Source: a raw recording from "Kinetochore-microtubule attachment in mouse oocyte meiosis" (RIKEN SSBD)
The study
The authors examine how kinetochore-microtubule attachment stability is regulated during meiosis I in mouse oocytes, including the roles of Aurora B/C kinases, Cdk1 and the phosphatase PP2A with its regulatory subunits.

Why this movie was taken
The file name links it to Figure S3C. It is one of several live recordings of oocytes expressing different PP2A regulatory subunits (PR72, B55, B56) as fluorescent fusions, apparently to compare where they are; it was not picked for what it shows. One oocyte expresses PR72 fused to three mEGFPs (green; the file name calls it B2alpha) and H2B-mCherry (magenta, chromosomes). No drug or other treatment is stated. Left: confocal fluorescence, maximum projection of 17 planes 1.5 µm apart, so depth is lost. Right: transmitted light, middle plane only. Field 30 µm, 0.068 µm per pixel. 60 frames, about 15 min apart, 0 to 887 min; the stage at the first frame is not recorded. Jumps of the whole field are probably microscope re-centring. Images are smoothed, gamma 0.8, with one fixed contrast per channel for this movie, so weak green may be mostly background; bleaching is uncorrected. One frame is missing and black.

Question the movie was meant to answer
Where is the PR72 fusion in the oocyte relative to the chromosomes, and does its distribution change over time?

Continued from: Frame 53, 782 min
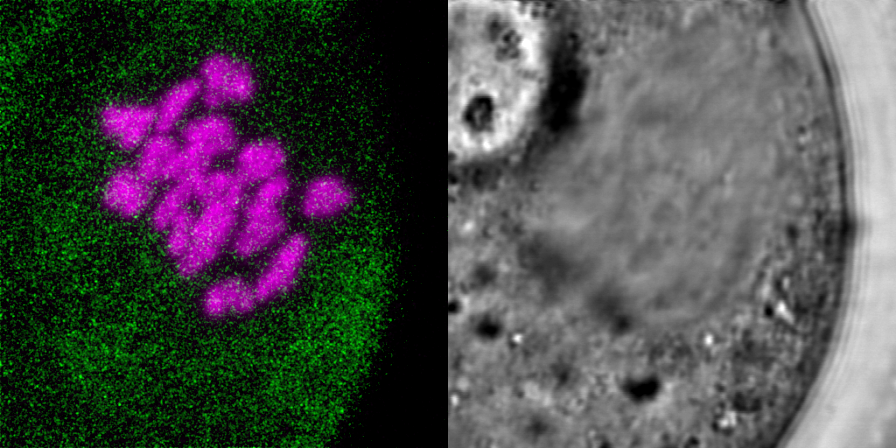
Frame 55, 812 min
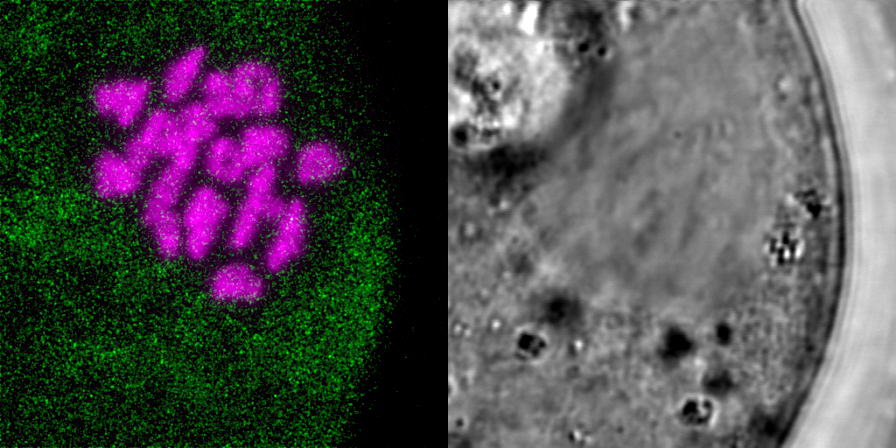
The oocyte remains in metaphase I, with its bivalents spread over a rounder array but apparently held by a working spindle. By 797 min the H2B-mCherry rods nearer the cortex have swung by roughly 15° and become clearly separate. At 812 min they lie nearly parallel to faint striations that have reappeared in the granule-poor zone. This weakens the alternative of microtubule disorganisation at 767–782 min; tilt or a different focal plane better explains the mottling.

A small ring with a paler centre emerges within the array, and the group at the end away from the cortex opens into several lobes around a similar gap. The rings could be bivalents whose homologues are joined by chiasmata at both ends, though overlapping bodies could mimic this. About 15–20 bodies remain, with no two sets moving poleward, arguing against widespread homologue separation. A tilted plate probably explains most of the spread, perhaps with some uneven alignment.

The PR72 fusion stays in cytoplasm flanking the spindle on both sides, depleted around the chromosomes, without kinetochore foci.

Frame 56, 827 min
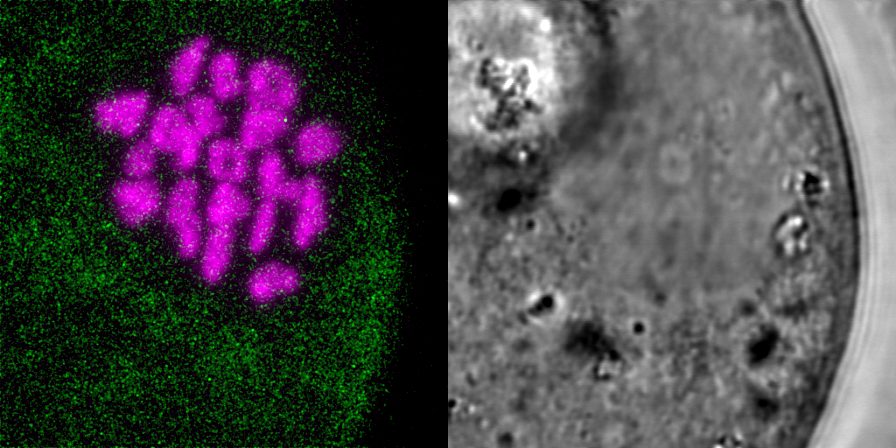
The oocyte is still in metaphase I, and its bivalents have become more distinct without moving apart as two sets. The H2B-mCherry array stays about 17–18 µm across while gaps open within it: the lobed group farthest from the cortex resolves into a two-lobed body and a ring-like one. Roughly 17–20 bodies are now separable, close to the 20 bivalents expected and far from the 40 that full homologue separation would give. This strengthens the view that most chiasmata and arm cohesion persist.

The small ring also persists, and transmitted light shows a matching ring in its single plane, so it is probably one ring bivalent rather than overlapping bodies. Neighbouring rods swing slightly and now converge a little toward one end, as fibres focusing on a pole would make them, although striations are faint. A tilted, more face-on plate probably explains much of the spread.

The PR72 fusion remains in flanking cytoplasm, depleted around the chromosomes; one bright speck beside a bivalent is probably noise.

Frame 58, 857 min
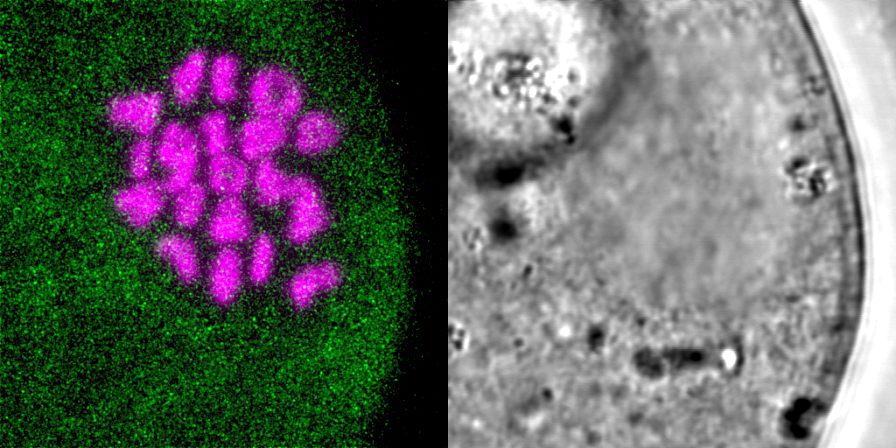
The oocyte is still in metaphase I, and its spindle has probably turned so that the plate is now seen nearly face-on. By 842 min two columns of joined H2B-mCherry bodies have each parted into separate pieces, and by 857 min about 19–20 bodies fill an evenly spaced disc, close to one per bivalent. The disc is nearly as wide in one direction as in the other, roughly 15 by 16 µm, and no wider than the earlier band was long; the granule-poor zone is rounded without clear fibres, as expected when looking down a spindle axis. Some misalignment may remain, since one body lies outside the disc. A count near 20 rather than 40 argues against widespread homologue separation.

The large vacuole has expanded or moved toward the spindle and could be tilting it.

The PR72 fusion looks brighter throughout the cytoplasm at 857 min, but transmitted light brightens too, so real accumulation is uncertain. Depletion around chromosomes persists, without kinetochore foci.

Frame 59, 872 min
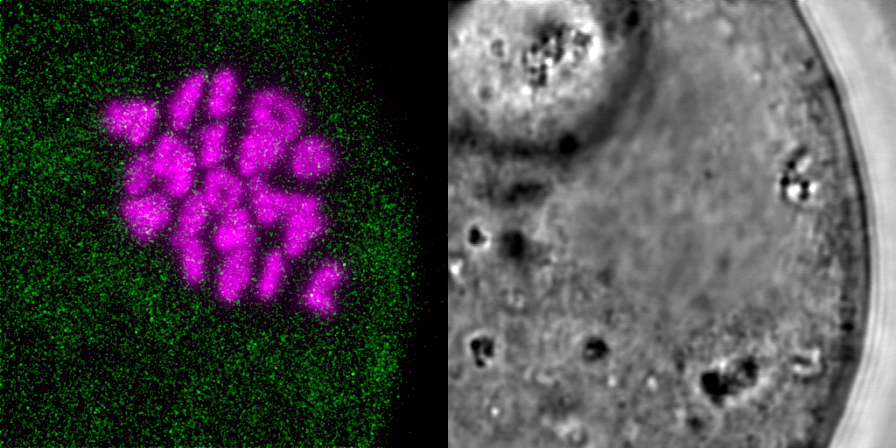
The oocyte remains in metaphase I, about 13.8 h after germinal vesicle breakdown, with its bivalents held in a nearly fixed arrangement. Almost every H2B-mCherry body keeps the same neighbours, and the disc stays about 16–17 µm across. That fits a plate of attached chromosomes seen nearly face-on better than free scatter. Small local shifts continue: a bent body at the edge away from the cortex straightens and swings inward to touch its neighbours, while the outlier at the opposite corner curls into a C and stays apart. The latter may be a misaligned bivalent, though tilt could change its outline. Two ring-like bodies persist, supporting ring bivalents with homologues still joined. No two sets separate, so anaphase has not begun.

The PR72 fusion's brightening at 857 min has reversed, so it was probably a fluctuation in imaging rather than accumulation. The remaining signal is cytoplasmic and weak around the chromosomes, with no kinetochore foci.

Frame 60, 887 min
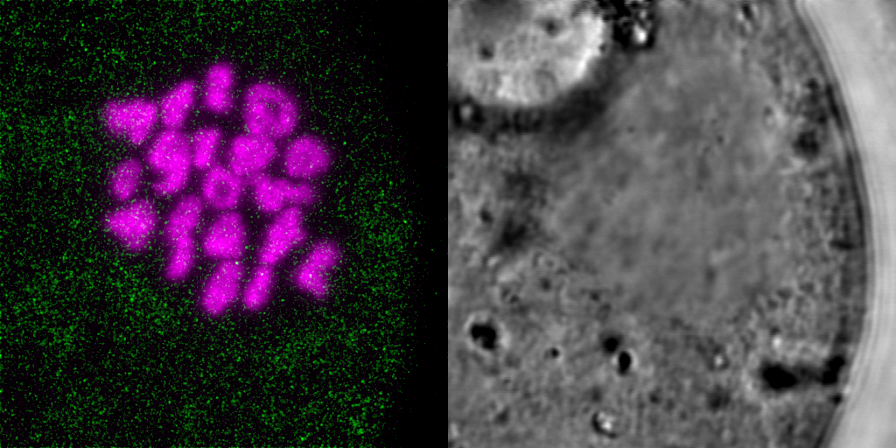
The oocyte ends the recording still in metaphase I, about 14 h after germinal vesicle breakdown, with its bivalents joined and no anaphase. The H2B-mCherry disc stays about 16–17 µm across while small shifts open gaps inside it: the large ring parts from the block beside it, and a crosswise two-lobed body from its rod-shaped neighbour. About 19–20 bodies are now distinct. With its centre clearer, the large ring better fits a bivalent whose homologues are held by chiasmata at both ends. The C-shaped outlier moves inward by about 1.5 µm but stays separate. Unresolved attachments could be keeping the checkpoint active, though strain, imaging or PR72 expression could also explain the delay.

The vacuole retreats about 3 µm without the disc turning, weakening my suggestion that it tilts the spindle.

The PR72 fusion remains diffuse and cytoplasmic, weaker around the chromosomes. Scattered specks over bivalents form no paired kinetochore pattern. Over the movie its distribution changed in two ways: it gained access at envelope breakdown and was then partly excluded as the spindle formed. Its cytoplasmic signal also fell to less than half its early level, mostly after 450 min, while H2B-mCherry brightened; bleaching, protein loss and depth cannot be told apart. Strong chromosomal recruitment was never seen, but weak binding could be hidden.

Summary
This mouse oocyte resumes meiosis and builds a spindle without centrosomes, but never divides. At 0 min its envelope is intact, with chromatin around the nucleolus. The envelope breaks down between 30 and 45 min, probably through rising Cdk1 activity. The chromosomes then condense and, by 120 min, surround an open centre, probably a microtubule mass. By 195 min they form a band among fibre-like striations, suggesting a bipolar spindle. Stragglers join the plate by about 451 min, with excursions that probably reflect attachments being made and corrected, and the plate is most compact at 526 and 571 min. Aurora B/C and PP2A regulate such attachments in other work; this movie does not test them.

Fibres and plate turn together, fastest from 511 to 571 min and then slowly until about 722 min. At 737–782 min the plate seems to break up, but it broadens only along the spindle axis, and by 857–887 min 19–20 bodies form a nearly round, stable disc. A plate tilting until seen nearly face-on explains this better, perhaps with some misalignment. Homologues appear to stay joined, without anaphase or polar body formation.

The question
The PR72 fusion is mainly cytoplasmic. At 0 min its nuclear signal is about a quarter of the cytoplasmic level, and it becomes nearly uniform after envelope breakdown at 45 min. As the spindle forms it is partly excluded: spindle signal equals that of flanking cytoplasm at 120 min, is about 13% lower at 195 min, 35–40% lower at 301 min and about half at 526 min. Two sibling PR72 oocytes show the same dark spindle, ringed by signal when seen face-on, which supports real exclusion. At no stage does it form persistent chromosomal or kinetochore foci, including over well-separated bivalents at 887 min, whereas a B56 fusion in the same study forms clear foci on chromosomes.

The movie answers partly. It argues against strong recruitment, but weak binding could be hidden by low signal, autofluorescence and projection. Cytoplasmic signal falls by more than half, mostly after 450 min, but bleaching, protein loss and depth cannot be separated. Late in the movie, cell curvature distorts the measure of spindle depletion.

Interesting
1. No anaphase occurs about 14 h after envelope breakdown; in another study it came after about 8 h of culture (PMC4016838). Two sibling PR72 oocytes also show no anaphase in the frames checked, and a third seems to divide only in the last two frames, while one B56 and one B55 oocyte, recorded on another day, seem to divide by about 375 and 440 min. PR72 overexpression, acting through prolonged checkpoint signalling or otherwise, or conditions of that session could explain it. The delay is certain, its cause unknown. Compare uninjected, unimaged and low-expression oocytes on the same day, measure Mad2 and securin, and try Mps1 inhibition.

2. The plate turns by roughly 170° in the field between 496 and 692 min, while the nearby cortex shifts about 50° the same way, leaving over 100° of turning within the cell without the spindle clearly reaching the cortex. Actin forces could turn it while failing to anchor it, or the large vacuole beside it could obstruct it, although the vacuole's retreat at 887 min left the disc unturned. I am fairly sure of turning, unsure of mechanism. Image tubulin and actin in the whole cell in 3D, with and without actin inhibitors.

3. Two ring-shaped bodies persist late, probably bivalents with chiasmata at both ends. I am moderately confident, since projection can mimic rings. Label centromeres and cohesin, resolve them in 3D, then count crossovers in chromosome spreads.

